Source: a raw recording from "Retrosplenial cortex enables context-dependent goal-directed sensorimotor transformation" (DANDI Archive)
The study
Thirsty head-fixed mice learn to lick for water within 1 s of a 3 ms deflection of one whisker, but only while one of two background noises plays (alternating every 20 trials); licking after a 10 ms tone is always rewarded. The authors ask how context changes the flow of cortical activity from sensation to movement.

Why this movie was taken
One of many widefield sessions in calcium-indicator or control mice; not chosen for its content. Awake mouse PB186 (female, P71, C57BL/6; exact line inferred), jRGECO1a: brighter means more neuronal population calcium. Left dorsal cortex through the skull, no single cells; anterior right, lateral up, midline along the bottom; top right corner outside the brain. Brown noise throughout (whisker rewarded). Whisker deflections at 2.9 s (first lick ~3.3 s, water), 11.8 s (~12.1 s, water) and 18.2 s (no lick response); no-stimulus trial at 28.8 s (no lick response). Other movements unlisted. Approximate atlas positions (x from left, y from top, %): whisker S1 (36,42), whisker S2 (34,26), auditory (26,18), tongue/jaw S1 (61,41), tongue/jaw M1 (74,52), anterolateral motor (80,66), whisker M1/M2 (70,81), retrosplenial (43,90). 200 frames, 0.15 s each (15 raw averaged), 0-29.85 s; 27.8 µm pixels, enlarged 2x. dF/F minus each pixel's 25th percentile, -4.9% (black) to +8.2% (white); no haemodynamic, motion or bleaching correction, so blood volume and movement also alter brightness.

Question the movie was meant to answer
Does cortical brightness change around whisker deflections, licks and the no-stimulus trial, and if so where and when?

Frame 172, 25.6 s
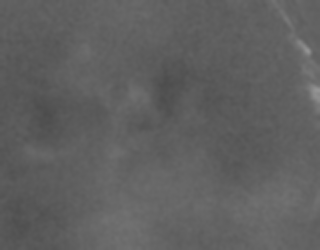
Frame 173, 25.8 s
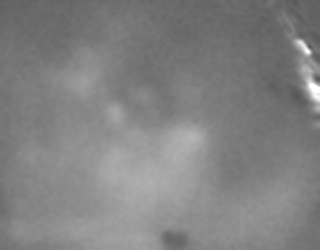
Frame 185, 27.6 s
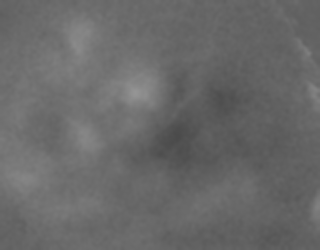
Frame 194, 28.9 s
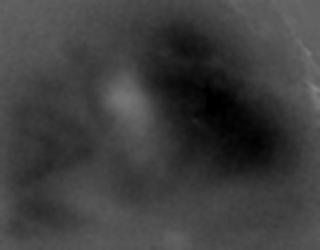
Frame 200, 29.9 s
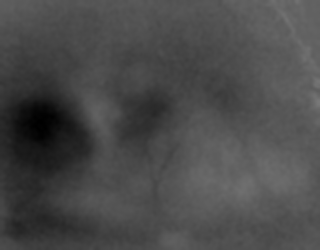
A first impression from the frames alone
The mouth-motor network goes dark as a near-negative image of its active state, beside a still active whisker patch, before the widest lull of the movie. Seen: at 28.9 s a smooth arc falls to the bottom of the scale, while cortex immediately posterior to it, at whisker S1, stays bright with a steep border. The arc covers much the same cortex that forms a bright band at 15.8, 18.8, 20.7 and 21.3 s. Earlier notes date its onset to about 28.2 s, before the no-stimulus trial, with a half-field lull following. A residual lull in probable visual cortex is still deep at 29.9 s. Inference: a connected network, rather than a vascular territory, may be withdrawing its activity together. This could be loss of thalamic drive, active inhibition during withheld orofacial movement, or the leading part of a quiet-state pause that reaches areas at different times. The earlier notes favoured a synchronous pause, but the network-shaped first stage is not explained by a uniform pause. Displacement and blood absorption are uncorrected.

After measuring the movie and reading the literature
Mouth cortex dims beside an active whisker patch
In one awake mouse's recording, the part of cortex that controls the mouth dimmed for about a second while a neighbouring whisker patch stayed lit, and most of the imaged cortex then dimmed too; similar dimming was seen in two other mice and may be the brief local silences already known from slow brain waves.

What cannot be tested here comes first: no spikes, face video, pupil or haemodynamic correction were available, so silence of neurons, arousal state and cause are inferred. A fixed order across areas was tested and not found.

One event is clearly seen. For the last two seconds of this movie most of the imaged cortex goes dark, beginning in mouth cortex. A band over tongue/jaw S1, tongue/jaw M1 and ALM starts to fall at 28.2-28.35 s, half a second before the no-stimulus trial, and at tongue/jaw M1 reaches -4.6% at 28.95 s against an earlier minimum of -1.3%. At that moment an adjacent whisker patch is still lit, the largest such contrast in the movie. Whisker and visual cortex fall later; which is second depends on the measure, but visual cortex is the last to recover and ALM among the first.

The early dark band is the negative of the mouth network in 2 of 5 frames (r=-0.68 and -0.62; another session gives -0.70 and -0.62). By frame 194, which the reader chose, the match is poor. Of four bright counterparts cited, one (15.8 s) is wrong and one holds only for the later stage.

Blood, movement or stray light are unlikely as the main cause: arc changes reach three points in 150 ms against under one in the one tdTomato movie, shifts are small, and the control gives 0 template hits. One control movie is thin. Frame averaging and baseline subtraction could not produce the event; clipping hides its depth.

Arcs of this kind are seen by eye in 3 of 4 other jRGECO1a movies, including mice PB187 and PB177. But only about half of 18 template hits go clearly below baseline, arc and whisker patch usually covary (r=0.38-0.81), and visual cortex also darkens alone or first. Over 17 hits the late pattern was as common before as after (p=0.68). Mouth first and visual last by half-fall held in two events of the same mouse's other session and in neither measured event of PB187.

The simplest reading, by inference and at about 60%, is local down states or slow waves of quiet wakefulness; the end of facial movement is the main rival. Silent states in resting mice, local OFF periods and somatomotor-to-visual motifs are in print, and the same laboratory showed stimulus-evoked orofacial suppression (PMC8285666). The passages read of the source paper do not describe these events. What remains new is a small case: orofacial cortex and ALM darkening together, on their own, in task mice. Face video and pupil, which the authors recorded, with spikes, would settle it.

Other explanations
1. Ordinary fall of movement-related drive as face or jaw movement ends (about 25%). For: arc matches the mouth network; rec_16214018's dark episode ends in a bright burst with edge flicker at fr 77-78; half the template hits are falls from a bright state. Against: far below the ordinary inter-trial level here, and whisker and visual cortex darken too. Needs the face video; not run.
2. Active suppression of orofacial cortex to withhold licks (about 5%). Against: begins before the trial and involves visual cortex. Anticipation not excluded.
3. Blood, motion or stray light as main cause (about 10%). Against: fast rates, small shifts, match to a functional seed map, a lit patch adjacent; the control's dimmings are smooth, anchored at the anterior edge, about -1.2% at the arc. For: vessel contrast changes in dark frames, no haemodynamic correction, edge flicker mildly raised in fr 194-199, and only one control movie from one mouse. In the control the patch-minus-arc contrast also rises when the arc is dim (0.66 vs 0.01), smaller than here (max 1.03 vs 5.2).
4. Baseline subtraction and display: cannot make the event, do clip it.
5. Exactly synchronous pause: rejected for this event, arc and whisker S1 differ by 3-5 frames (0.45-0.75 s) in both measures.

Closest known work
Nearest in pattern: PMC8285666 (opened; Esmaeili 2021, same lab): after a whisker stimulus tjS1/tjM1 transiently decrease after whisker S1/S2 activate, in expert hit trials. Same: orofacial dark with whisker active, widefield red calcium. Differs: stimulus-locked and averaged; here spontaneous, deep, widespread.
Nearest in kind: PMC5401891 (opened; Shimaoka 2017): slow-wave motifs from anaesthesia to awakening, one from somatosensory/primary motor to visual cortex; its introduction notes silent states in resting awake mice. Differs: depolarising events, mostly anaesthetised, window without far frontal/lateral cortex.
PMC10015011 (opened): voltage waves in awake mice, with sleepiness episodes within awake sessions; no area-by-area dark sequence in the passages read.
PMC4686423 (opened; Lewis 2015): local OFF periods in awake mice on thalamic reticular stimulation; induced, electrodes.
PMC5174115 (opened): review, slow-wave activity follows structural networks.
PMC3928052 and PMC6632233 (Mohajerani 2013, 2010): cited there, not in the open collection; may already cover this.
Left as new: only the single-event description of an orofacial-ALM unit darkening on its own for several frames in task mice.

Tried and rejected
Onset-map Spearman against this event: 0.31 and 0.51 in the same mouse, 0.38 and -0.42 in PB187, but 0.47 and -0.40 for control dimmings and up to about 0.5 in sliding windows of every movie: not discriminating. Fixed arc-to-visual order: null, p=0.68, with a weak late template. 15.8 s as active counterpart: rejected, r=+0.60. Whisker-then-visual order in this movie: reverses with the half-fall measure. Dark arc with lit patch as a rule: rejected, the two usually covary (r=0.38-0.81). Template made from this movie's event, so its 0.83 there is circular; no spatial shuffle of the template was run. Two further hits in this movie (fr 133, 146) are shallow (arc +0.7 and -0.6).

